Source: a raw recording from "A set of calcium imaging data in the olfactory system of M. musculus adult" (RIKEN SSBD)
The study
Two-photon GCaMP imaging in living adult mice of olfactory sensory neurons and of mitral/tufted cell dendrites in olfactory bulb glomeruli, under controlled nasal airflow and odor presentation. Series vary airflow rate, odor, dilution, and periodic versus continuous airflow.

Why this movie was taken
It is one trial of a concentration series in a tracheotomized mouse. Indicator GCaMP3, in mitral/tufted cells (dendrites in glomeruli, inferred). Odor: acetophenone 1:300 (inferred from the file label). Artificial sniffing, one cycle per 0.6 s (inferred). Stimulus times are not recorded; onset near 55 s is inferred from other sampled trials of the series. Both panels show the same 497 x 24 µm strip, 0.66 µm per pixel (enlarged 3x). Top: gray fluorescence, fixed contrast, gamma 0.8, lightly smoothed. Bottom: dF/F against the 48-53 s mean, 4 µm blur, detector offset not subtracted: black no change, red +30%, yellow +80%, white +150% or more, blue -25%, cyan -50%. 208 frames, 0.106 s apart, each the mean of 3 scans, cover 48.0-69.8 s of a 73 s recording. No motion or bleaching correction; the fixed scale can clip strong signals.

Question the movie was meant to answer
Does mitral/tufted fluorescence change around odor presentation at this dilution, and if so where, when and in which direction?

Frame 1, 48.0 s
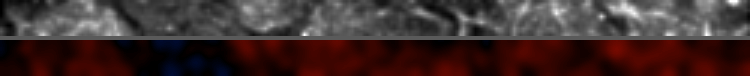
The strip crosses the glomerular layer of the olfactory bulb, where mitral and tufted cells spread their apical dendrites into glomeruli. There the dendrites receive glutamate from sensory axons that, as known from other work, share one odorant receptor type per glomerulus, while periglomerular and short-axon cells shape the input through inhibition. GCaMP3, inferred to be in the mitral/tufted cells, reports dendritic calcium entering through synaptic receptors and voltage-gated channels, so it can rise with excitation or fall when inhibition silences ongoing firing. Because the mouse is tracheotomized, nasal airflow is separated from its own breathing, and artificial sniffs every 0.6 s or so set sensory input. The trial asks which glomeruli acetophenone at this dilution drives or suppresses.

The dendrites are in their pre-odor state, about 7 s before the inferred onset. Patches of bright neuropil and thin processes mark labelled dendrites, and the dark gaps between them are probably vessels or borders between glomeruli. Calcium sits slightly above its own baseline mean along most of the strip, while one dim stretch next to the first bright patch sits at or just below it. This weak, broad elevation could be airflow-driven or spontaneous activity, or slow drift; a single frame cannot separate them.

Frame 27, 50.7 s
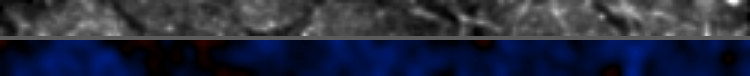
The mitral/tufted dendrites are still in their pre-odor state, and their calcium swings around baseline once every 0.6 s without settling at a new level. Peaks of roughly +5 to +10% near 48.6, 49.2, 49.8 and 50.4 s alternate with troughs of similar depth, the latest at 50.7 s. A rhythm this regular makes slow drift, which I had left open, an unlikely main cause.

The rhythm matches the artificial sniff: in other work, sensory axons lock to airflow without odor, thought to be partly through mechanosensation (PMC7378796). Glomeruli swing nearly together, with the far end peaking about 0.1 s before the first bright patch. The dim stretch beside that patch joins clearly only at 49.8 s and otherwise barely swings. Its sensory axons may respond weakly to airflow, since airflow-driven activity is known to differ between glomeruli (PMC13116878), or stronger inhibition may hold it flat. Such unequal swings also argue against a movement shared by the whole strip, though small focus shifts could add. No glomerulus shows a sustained response, so these swings are the background an odor response must exceed.

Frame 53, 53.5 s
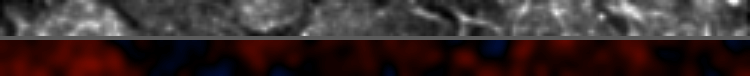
The mitral/tufted dendrites are still cycling around baseline at the artificial sniff pace, with no sustained odor response before the inferred onset. Calcium peaks near 51.0, 51.6, 52.2, 52.8 and 53.4 s and dips between, by about 5 to 10% each way. At 53.5 s the last peak is just passing and is clearest in the first bright patch, at about +9%.

The dim stretch beside that patch stays within a few percent of baseline and follows the rhythm at most weakly. It does not mirror its neighbours, so weak airflow input or stronger local inhibition explains it better than a reversed sniff phase. Its fluorescence is about two thirds of its neighbour's while its swing is several times smaller, so overall brightness alone does not set the rhythm. The shared swings fit a common airflow drive reaching many glomeruli. Dendrites and dark gaps keep their places, arguing against large sideways movement, though small focus shifts with the pulse or breathing could still contribute.

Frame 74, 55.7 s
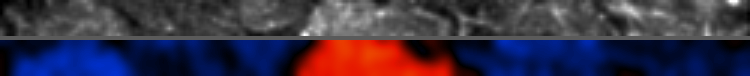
One glomerulus near the middle of the strip has now been strongly excited: its mitral/tufted dendrites go from slightly below baseline at 55.4-55.5 s to above +30% at 55.7 s. The rise fills about 100 µm, roughly one glomerulus, and stops sharply at the dark border with its neighbour. A focus shift would not pick out one territory like this, so synchronous input from sensory axons sharing one receptor is more likely. The timing fits the inferred odor onset.

Until then the 0.6 s swings continue, with a last ordinary peak at 55.2 s and a fall that begins as a normal sniff trough. The dim stretch stays nearly flat, a few percent below baseline.

The odor effect starts within that trough. As the middle glomerulus rises, the first bright patch keeps falling, to about -14% at 55.7 s, beyond any pre-odor trough, and the small round glomerulus is also lower than usual. The dendrites just beyond the excited glomerulus stay near -10% as well. Inhibition between glomeruli or less sensory input could silence ongoing firing there, and its start is nearly simultaneous with the excitation.

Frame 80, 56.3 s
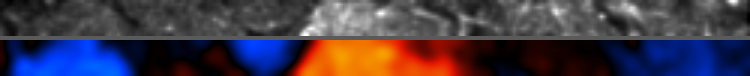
The excited middle glomerulus is now pulsing at about the pace of the artificial sniff. Its dendritic calcium peaks near 55.8 s, falls by 56.0 s without returning to baseline, then climbs above the first peak by 56.2-56.3 s, to between +30% and +80%. Each sniff probably delivers a fresh burst of odor-driven glutamate, while slow calcium clearance and GCaMP3 decay carry signal into the next cycle. Rising odor concentration or recruitment of more mitral/tufted firing could also enlarge the second peak.

Meanwhile the first bright patch sinks to about -23% and almost loses its sniff-paced swing, and the small round glomerulus falls to about -18%. The dim stretch between them stays near baseline. This selectivity argues against a focus shift and points to silenced ongoing firing. Periglomerular or short-axon cells could inhibit the dendrites, but elsewhere suppressed mitral/tufted calcium was nearly always matched by less glutamate arriving (PMC8059884), so reduced sensory release is at least as likely.

The nearest dendrites beyond the excited glomerulus miss their sniff peak at 55.8 s, staying near -10%, then climb to baseline at 56.3 s. Their brief suppression is over, while the far end keeps sinking.

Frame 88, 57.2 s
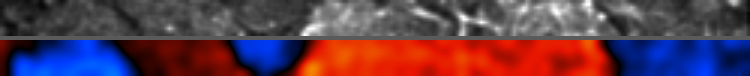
A second glomerulus has joined the response. The mitral/tufted dendrites just beyond the first excited one climb steadily through baseline at 56.3 s to nearly +20% at 56.6 s, ease by 56.8 s, then approach +30% at 57.2 s. The rise fills roughly 90 µm with sharp borders, so this is probably a separate receptor channel. It crosses baseline about 0.7 s, roughly one sniff, after the first, perhaps because its receptor is less sensitive, odor reaches its sensory neurons later, or its brief early suppression delays firing.

The first glomerulus keeps pulsing, troughing at 56.6 s and peaking at 56.8 s before falling again. The second peaks near those troughs, although the two swung together before odor, so odor has shifted their timing within the sniff. This opposition also argues against a shared focus shift.

The dim stretch is starting to respond too: it pulses to about +5% at 56.5 s and about +14% at 57.1 s, beyond its earlier swings, each time about 0.2 s after the first glomerulus peaks. A third input is probably being recruited with a phase of its own. The first bright patch and small round glomerulus stay low, and dendrites past the second glomerulus hold a weaker decrease through a full cycle.

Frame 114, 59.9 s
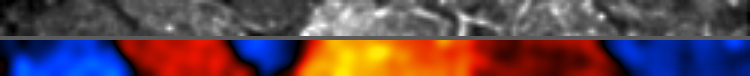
The third glomerulus, the dim stretch between the first bright patch and the small round glomerulus, is being recruited step by step. Its mitral/tufted calcium peaks once per sniff and each peak is higher: about +18% at 57.7 s, +24% at 58.2 s, +29% at 58.8 s and +34% at 59.5 s, with troughs that also rise. At 59.9 s it is climbing again from a trough. Suppressed dendrites on both sides argue against a focus shift. Gradual growth may reflect odor building up, slow calcium or GCaMP3 accumulation, release from inhibition, or facilitating sensory input, since glutamate signals that grow over repeated sniffs are known in this layer (PMC8059884).

The three excited glomeruli keep a fixed order within each sniff: the third peaks about 0.2 s after the first, and the second 0.3 s or slightly more after it, almost in opposition. The first nears +70%, higher in places, at 58.1 and 59.9 s while the second is weak, and they come closer at 59.0 s. Timing, and not only strength, therefore differs among glomeruli. The suppressed glomeruli remain low, with most of their sniff-paced swing gone, which supports loss of ongoing firing through inhibition or reduced sensory input.

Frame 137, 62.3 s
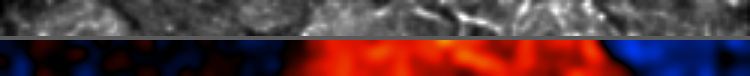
The odor response is now partly collapsing, after holding its pattern until about 61.5 s. The third glomerulus fails first: its pulses grow to about +42% at 61.3 s, the next reaches only about half that, and it is at baseline by 62.2 s. The first bright patch, whose suppression had been easing slightly, is still at -18% at 62.1 s, then returns to baseline within about 0.2 s; the small round glomerulus also recovers almost fully. Opposite responses converging on baseline argue against a focus shift and suggest that the drive behind both has weakened. Mitral/tufted cells there have probably resumed ongoing firing.

The first excited glomerulus pulses every sniff at nearly constant height, about +65-70%, until 61.6 s, but the peak at 62.2 s reaches only about +43%. The second, whose peaks had been shrinking slowly, now holds near +25% without its usual trough, ending the alternation. Both changes fit odor leaving the airflow, although offset is unrecorded and adaptation or altered sniff timing remains possible.

Both stay well above baseline, perhaps through lingering odor, persistent firing or slow calcium clearance. Dendrites beyond the second remain suppressed, easing mainly at the far end, so recovery differs among glomeruli.

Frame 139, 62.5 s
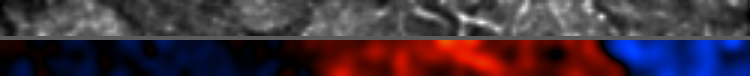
The first two excited glomeruli are now losing calcium together. In the first, mitral/tufted dendrites drop within about 0.2 s from just above +30% to weakly above baseline, while the second falls less, with its central part reaching about baseline. So fast a loss suggests calcium entry has largely paused and clearance is winning. Their shared fall, where they used to alternate, fits fading odor drive, but an ordinary trough between sniffs could look the same until the next cycle.

A thin oblique strip near the border between the two stays near or above +30%. It lies along a bright process, perhaps a dendrite with more calcium or slower clearance, though slight movement of so bright a structure could mimic this.

The first bright patch and small round glomerulus hold near baseline, supporting their release from suppression. Beyond the second glomerulus, dendrites remain near -25% and the far end is low again, so the easing I noted there was only brief; inhibition or reduced input probably persists.

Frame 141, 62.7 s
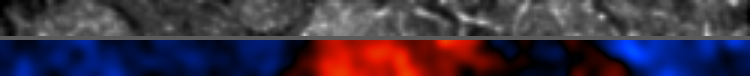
The first excited glomerulus is being driven again, but more weakly: its mitral/tufted dendrites climb within about 0.2 s from weakly above baseline to nearly +30%, most strongly in the part nearest the small round glomerulus. New calcium entry is needed for this, so the pause at 62.5 s was at least partly a trough between sniffs. Yet this peak is about a third lower than the one at 62.2 s, as expected if odor drive is fading with each sniff. Lingering odor could fuel what remains, although airflow alone can evoke some input.

The second glomerulus keeps falling, its centre reaching baseline or just below, and it misses the sniff peak it should give about now, so its odor drive seems to have ended. The oblique strip near their border fades at its far end, which favours slower calcium clearance there over a lasting difference.

The first bright patch and small round glomerulus dip to about -9%, as deep as their pre-odor sniff troughs, so airflow-paced cycling is probably returning. The dim stretch, which hardly swung before odor, drifts instead to about -7%, slightly below its earlier range. Beyond the second glomerulus, suppression persists.

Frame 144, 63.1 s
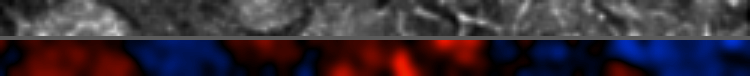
The mitral/tufted dendrites nearest the small round glomerulus are losing calcium again, so the re-excitation at 62.7 s was brief. That part of the first excited glomerulus falls steadily from nearly +30% to just above baseline by 63.1 s, as expected if input has paused and clearance dominates. Small areas farther along the glomerulus stay near +30%, perhaps in dendrites with larger residual calcium. The second glomerulus does not rise in exchange and hovers around baseline, so the alternation is gone, which favours ended odor drive there.

The first bright patch climbs from its dip to about +9% by 63.0 s, the height of its pre-odor sniff peaks, and the small round glomerulus rises less. Airflow-driven cycling has therefore probably resumed, making renewed inhibition a less likely cause of the 62.7 s dip. Rebound firing could add to the rise. The dim stretch between them takes no part and stays a little below baseline; it swung little before odor too, but now sits lower.

Beyond the second glomerulus, dendrites pulse with the same sniff, the far end nearly reaching baseline at 63.0 s before sinking again. Airflow input is returning there on top of a remaining decrease.

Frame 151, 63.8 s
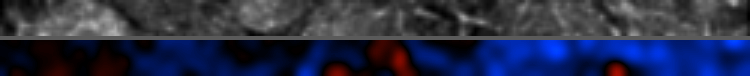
The second excited glomerulus has passed from excitation into a decrease. Its mitral/tufted calcium, near baseline at 63.1 s, is below it by 63.2-63.3 s and stays low through a full sniff cycle, averaging about -10% and approaching -25% in places by 63.8 s. Slow calcium clearance alone would stop at baseline, so ongoing activity has probably fallen below its pre-odor level, through lingering inhibition, after-hyperpolarization or adapted sensory axons. The first bright patch still peaks above baseline, arguing against uniform bleaching.

The first excited glomerulus rises again to nearly +20% at 63.4 s, one sniff after its last peak and lower than it, then falls to near baseline except for small residual spots. The first bright patch and small round glomerulus dip at 63.3-63.4 s and rebound at 63.6 s, about 0.2 s later, so a shared focus shift is unlikely. Before odor the same glomeruli peaked almost together, so the first excited one keeps its odor-shifted timing as its drive fades.

The dim stretch stays at about -8%, perhaps sharing the post-excitatory decrease. The second glomerulus rises slightly with the bright patch at 63.6 s, and dendrites beyond it pulse below baseline, so airflow reaches them while their suppression persists.

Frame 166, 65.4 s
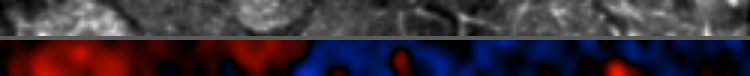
The glomeruli that odor suppressed are now overshooting baseline. In the first bright patch, mitral/tufted calcium peaks at 64.2, 64.8 and 65.4 s, with weaker levels between, at the artificial sniff pace. The last peak averages about +16%, with spots near +25%, and exceeds its pre-odor peaks of about +10%; the small round glomerulus rises in step. The average over a whole sniff is also slightly above baseline. Airflow-driven input is probably meeting less inhibition, with rebound excitability adding to it.

The dim stretch climbs slowly from about -9% to baseline near 64.8 s and is a few percent above it afterwards, with no clear sniff rhythm, as before odor.

The first excited glomerulus gives a small peak at 64.0 s, then ever weaker ones near 64.6 and 65.2 s on a falling level that passes below baseline. Each comes about 0.2 s before the bright patch peaks, still at its odor-period timing. Lingering inhibition or adapted input could explain the fall. Its small high spots outlast its pulses, so slight tissue displacement is likelier than the residual calcium I suggested.

The second glomerulus and dendrites beyond it pulse weakly at sniff pace but stay below baseline even at 65.4 s, so recovery is unproven.

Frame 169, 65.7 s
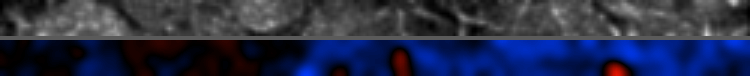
The overshoot in the formerly suppressed glomeruli is a brief pulse, not a new resting level. Mitral/tufted dendrites in the first bright patch lose calcium steadily from about +16% at 65.4 s to around baseline, slightly below in places, by 65.7 s, and the small round glomerulus falls with them. A fall within half a sniff cycle suggests that airflow-driven input has paused and clearance is winning, with GCaMP3 decay limiting how fast the drop appears. Renewed inhibition could add to it.

The second excited glomerulus and the dendrites beyond it sink together from about -5% to between -10 and -15%, so their easing at 65.4 s was again temporary. This is probably a sniff trough on top of a lasting post-odor decrease. The first excited glomerulus dips and returns to about -8%, staying below baseline.

Because much of the strip falls at once, a small focus shift could contribute, but the dim stretch changes by only a few percent, staying patchily near or just above baseline, as expected for a glomerulus with little airflow swing.

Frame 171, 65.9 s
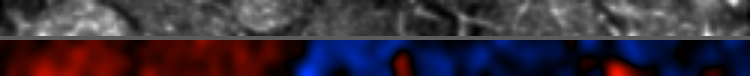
The formerly suppressed glomeruli are being driven again. Mitral/tufted dendrites in the first bright patch climb from around baseline at 65.7 s to about +13% by 65.9 s, about half a second after their last high, and the small round glomerulus rises with them. Fresh calcium entry at the sniff pace supports returning airflow-driven activity, with inhibition probably still relaxed.

The dim stretch now rises with them, from baseline to about +9%, one of the few times it clearly joins an airflow pulse. Its airflow input may have gained strength, or its inhibition may have weakened, after odor; one pulse cannot say which.

The first excited glomerulus does not respond and stays near -11%, with a sharp border beside the small round one. Adapted sensory input or lingering inhibition could still hold it down, and this contrast argues against a uniform focus shift. The second glomerulus and dendrites beyond it ease toward baseline, probably with the same sniff, but earlier easings reversed, so lasting recovery remains unproven.

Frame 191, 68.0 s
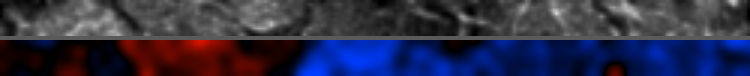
The post-odor state is splitting: most mitral/tufted dendrites have returned to airflow-paced cycling, while the first excited glomerulus sinks further. Its calcium stays low through every phase and slides from about -12% to about -20% by 68.0 s, with hardly any pulses left. Adapted sensory axons could no longer relay airflow, or inhibition or after-hyperpolarization could outlast the odor. A slow local focus change also remains possible, since a small displaced-looking spot there fades too.

The first bright patch and small round glomerulus peak at 66.0, 66.6, 67.2 and 67.8 s, with troughs near 66.3, 66.9 and 67.5 s, once per artificial sniff. The peaks at 66.0 and 66.6 s, about +18%, are nearly twice the pre-odor ones. The second glomerulus swings with them, touching or just exceeding baseline at each high before falling again. Its decrease has therefore become phasic, a partial recovery.

The dim stretch stays above baseline throughout. It peaks with the patch at 66.0 s, then drifts at a few percent with little rhythm, and climbs to about +16% at 67.8 s. At 66.2 and 68.0 s it is still elevated as the bright patch drops, so it may lag slightly.

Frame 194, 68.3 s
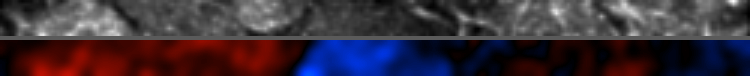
Another sniff-paced pulse is spreading through most mitral/tufted dendrites, but the first excited glomerulus does not join it. In the first bright patch, calcium bottoms out slightly below baseline at 68.1 s, then climbs to about +12%, higher in places, by 68.3 s, about 0.6 s after its last high. The small round glomerulus rises in step. Airflow probably brings fresh glutamate from sensory axons, reopening calcium entry in both.

The dim stretch loses calcium while the bright patch starts up, reaching its weakest level, still just above baseline, at 68.2 s before rising again. This supports a lag of about one frame, perhaps from later sensory input or slower clearance.

The second glomerulus climbs from clearly low to patchily at or just above baseline, so its recovery remains phasic; dendrites at the far end recover less. The first excited glomerulus stays near -20%, with a sharp border beside the rising round one. A shared fast focus shift would not explain this contrast, but adapted axons, lingering inhibition and slow local displacement all remain possible.

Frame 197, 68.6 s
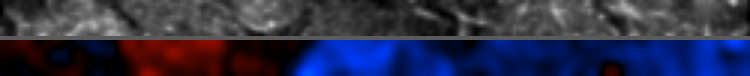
The sniff-driven pulse is ending, and the glomeruli leave it in sequence. Mitral/tufted dendrites in the second glomerulus and beyond weaken first, slipping clearly below baseline by 68.5 s and lower by 68.6 s, especially at the far end. Their recovery remains phasic. The first bright patch and small round glomerulus are still high at 68.4 s, then fall to near baseline by 68.6 s, with parts of the bright patch just below it. Calcium entry has probably paused between airflow pulses, leaving clearance and GCaMP3 decay to dominate.

The dim stretch peaks around 68.4-68.5 s and is still clearly elevated at 68.6 s, again supporting a lag. Later sensory input would delay both rise and fall, while slower clearance would mainly prolong the fall; these frames cannot separate them.

The first excited glomerulus stays near -20% throughout, so its post-odor decrease persists. The same order, far end first and bright patch about 0.1 s later, was present before odor, so it is probably part of the airflow response itself. The staggered declines argue against one shared focus shift, though movement could still add to them.

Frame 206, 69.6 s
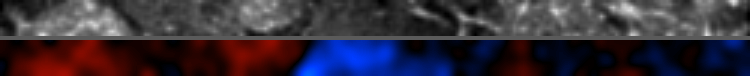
Most mitral/tufted dendrites complete another airflow-paced cycle and begin the next, while the first excited glomerulus stays silenced. Calcium in the first bright patch and small round glomerulus recovers to about +10% by 69.0 s, drops just below baseline by 69.3 s, then climbs to roughly +12% by 69.6 s, about 0.6 s after the last high. The second glomerulus and dendrites beyond it follow, but reach only patchy baseline before falling well below it, so their recovery remains partial.

The dim stretch is still elevated at the 69.3 s trough and weakest at 69.5-69.6 s, as the bright patch rises. This again supports a lag.

The fall after 69.1 s takes about 0.2 s, like those in earlier cycles, and dims bright processes too, so pulsatile focus shifts may add to it. Sideways movement is too small to explain it, and the steady neighbours argue for an airflow response in most of the swing. The first excited glomerulus holds near -20% through both phases, consistent with adapted sensory axons or lingering inhibition, though slow displacement remains possible. The strongest early responder is thus now the least responsive to airflow.

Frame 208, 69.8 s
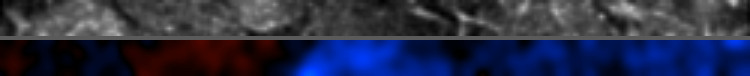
The airflow-driven pulse is ending, and the glomeruli again leave it in sequence. Mitral/tufted dendrites in the second glomerulus and beyond drop first, from patchy baseline to clearly below it by 69.7-69.8 s. The first bright patch falls from about +12% to around baseline by 69.8 s, and the small round glomerulus, usually in step with it, stays slightly higher. The dim stretch gains a few percent at 69.7 s while the bright patch is already falling, and remains weakly elevated. A rise that comes late, as well as a late fall, favours delayed input over slower clearance alone, although so small a change is tentative.

The first excited glomerulus holds near -20%, so its decrease outlasts the recording shown. Over this trial, acetophenone probably excited some glomeruli and suppressed others at the same time. The suppressed ones regained airflow-paced cycling, those at the far end from a lower level, while the strongest early responder stayed depressed, perhaps through adapted axons or lingering inhibition. Movement could still deepen these fast, shared falls.

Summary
Mitral and tufted cell dendrites collect glutamate from sensory axons inside glomeruli, while local interneurons restrain them; GCaMP3 reports the resulting calcium. Before 55 s, most glomeruli swung by 5 to 10% around baseline every 0.6 s, matching the artificial sniff; one dim stretch barely swung. From 55.6 s a middle glomerulus was strongly excited, pulsing at sniff pace to about +70%. Its neighbour missed one sniff peak, then rose through baseline at 56.3 s to about +30%. The dim stretch, a third glomerulus, began pulsing at 56.4 s and grew sniff by sniff to about +42% at 61.3 s. Meanwhile the first bright patch, the small round glomerulus and dendrites at the far end fell by roughly 15 to 25% and lost most of their sniff swing, through inhibition or reduced sensory input. From about 61.8 s the pattern collapsed, probably as odor left. The bright patch and round glomerulus returned to baseline by 62.3 s, resumed cycling and overshot, most at 66.0-66.6 s. The second glomerulus and far dendrites cycled again from a lower level. The first excited glomerulus gave shrinking pulses, sank below baseline after 64 s and was near -20% at 69.8 s.

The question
Yes: fluorescence changes around the inferred odor onset, in both directions and glomerulus by glomerulus. At 57.2 s two adjacent glomeruli are excited, the third is starting, and the bright patch, round glomerulus and far dendrites are suppressed. Most excitation and part of the suppression end around 61.8-63.1 s, and a new decrease holds the first responder low at 65.9 and 69.8 s. The movie answers where and in which direction clearly for this strip, but when only partly, because odor times are unrecorded. A single trial without an airflow-only control cannot firmly assign the changes to acetophenone, and focus movement could alter small or late signals.

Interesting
1. The strongest early responder becomes the least responsive to airflow. Its axons may adapt, as after longer odor exposure in other work (PMC4585128), or inhibition may outlast the odor. I am fairly sure of the decrease, though slow focus drift could contribute, and unsure of the cause. Imaging sensory axons and dendrites together, with a structural reference dye and longer recording, would test this.

2. Odor reorders timing within the sniff. The two main responders swing together before odor but nearly alternate during it, and the third peaks about 0.2 s after the first, cycle after cycle. Timing could therefore carry odor information. My confidence is high for these lags and low for the roughly one-frame lag of the dim stretch behind the bright patch late on. Fast line scans locked to recorded airflow, with varied sniff rates and odors, would test it.

3. Suppressed glomeruli overshoot: bright-patch peaks reach 14 to 18% at 64.2-66.6 s, against about 10% before odor. This could be rebound excitability or airflow input meeting less inhibition. I am fairly sure it exceeds pre-odor swings and unsure of the mechanism. Suppression itself may come from reduced glutamate release more than from direct inhibition of the dendrites (PMC8059884). Repeated trials, glutamate imaging, stopping airflow at odor offset, and local GABA receptor block would separate these.

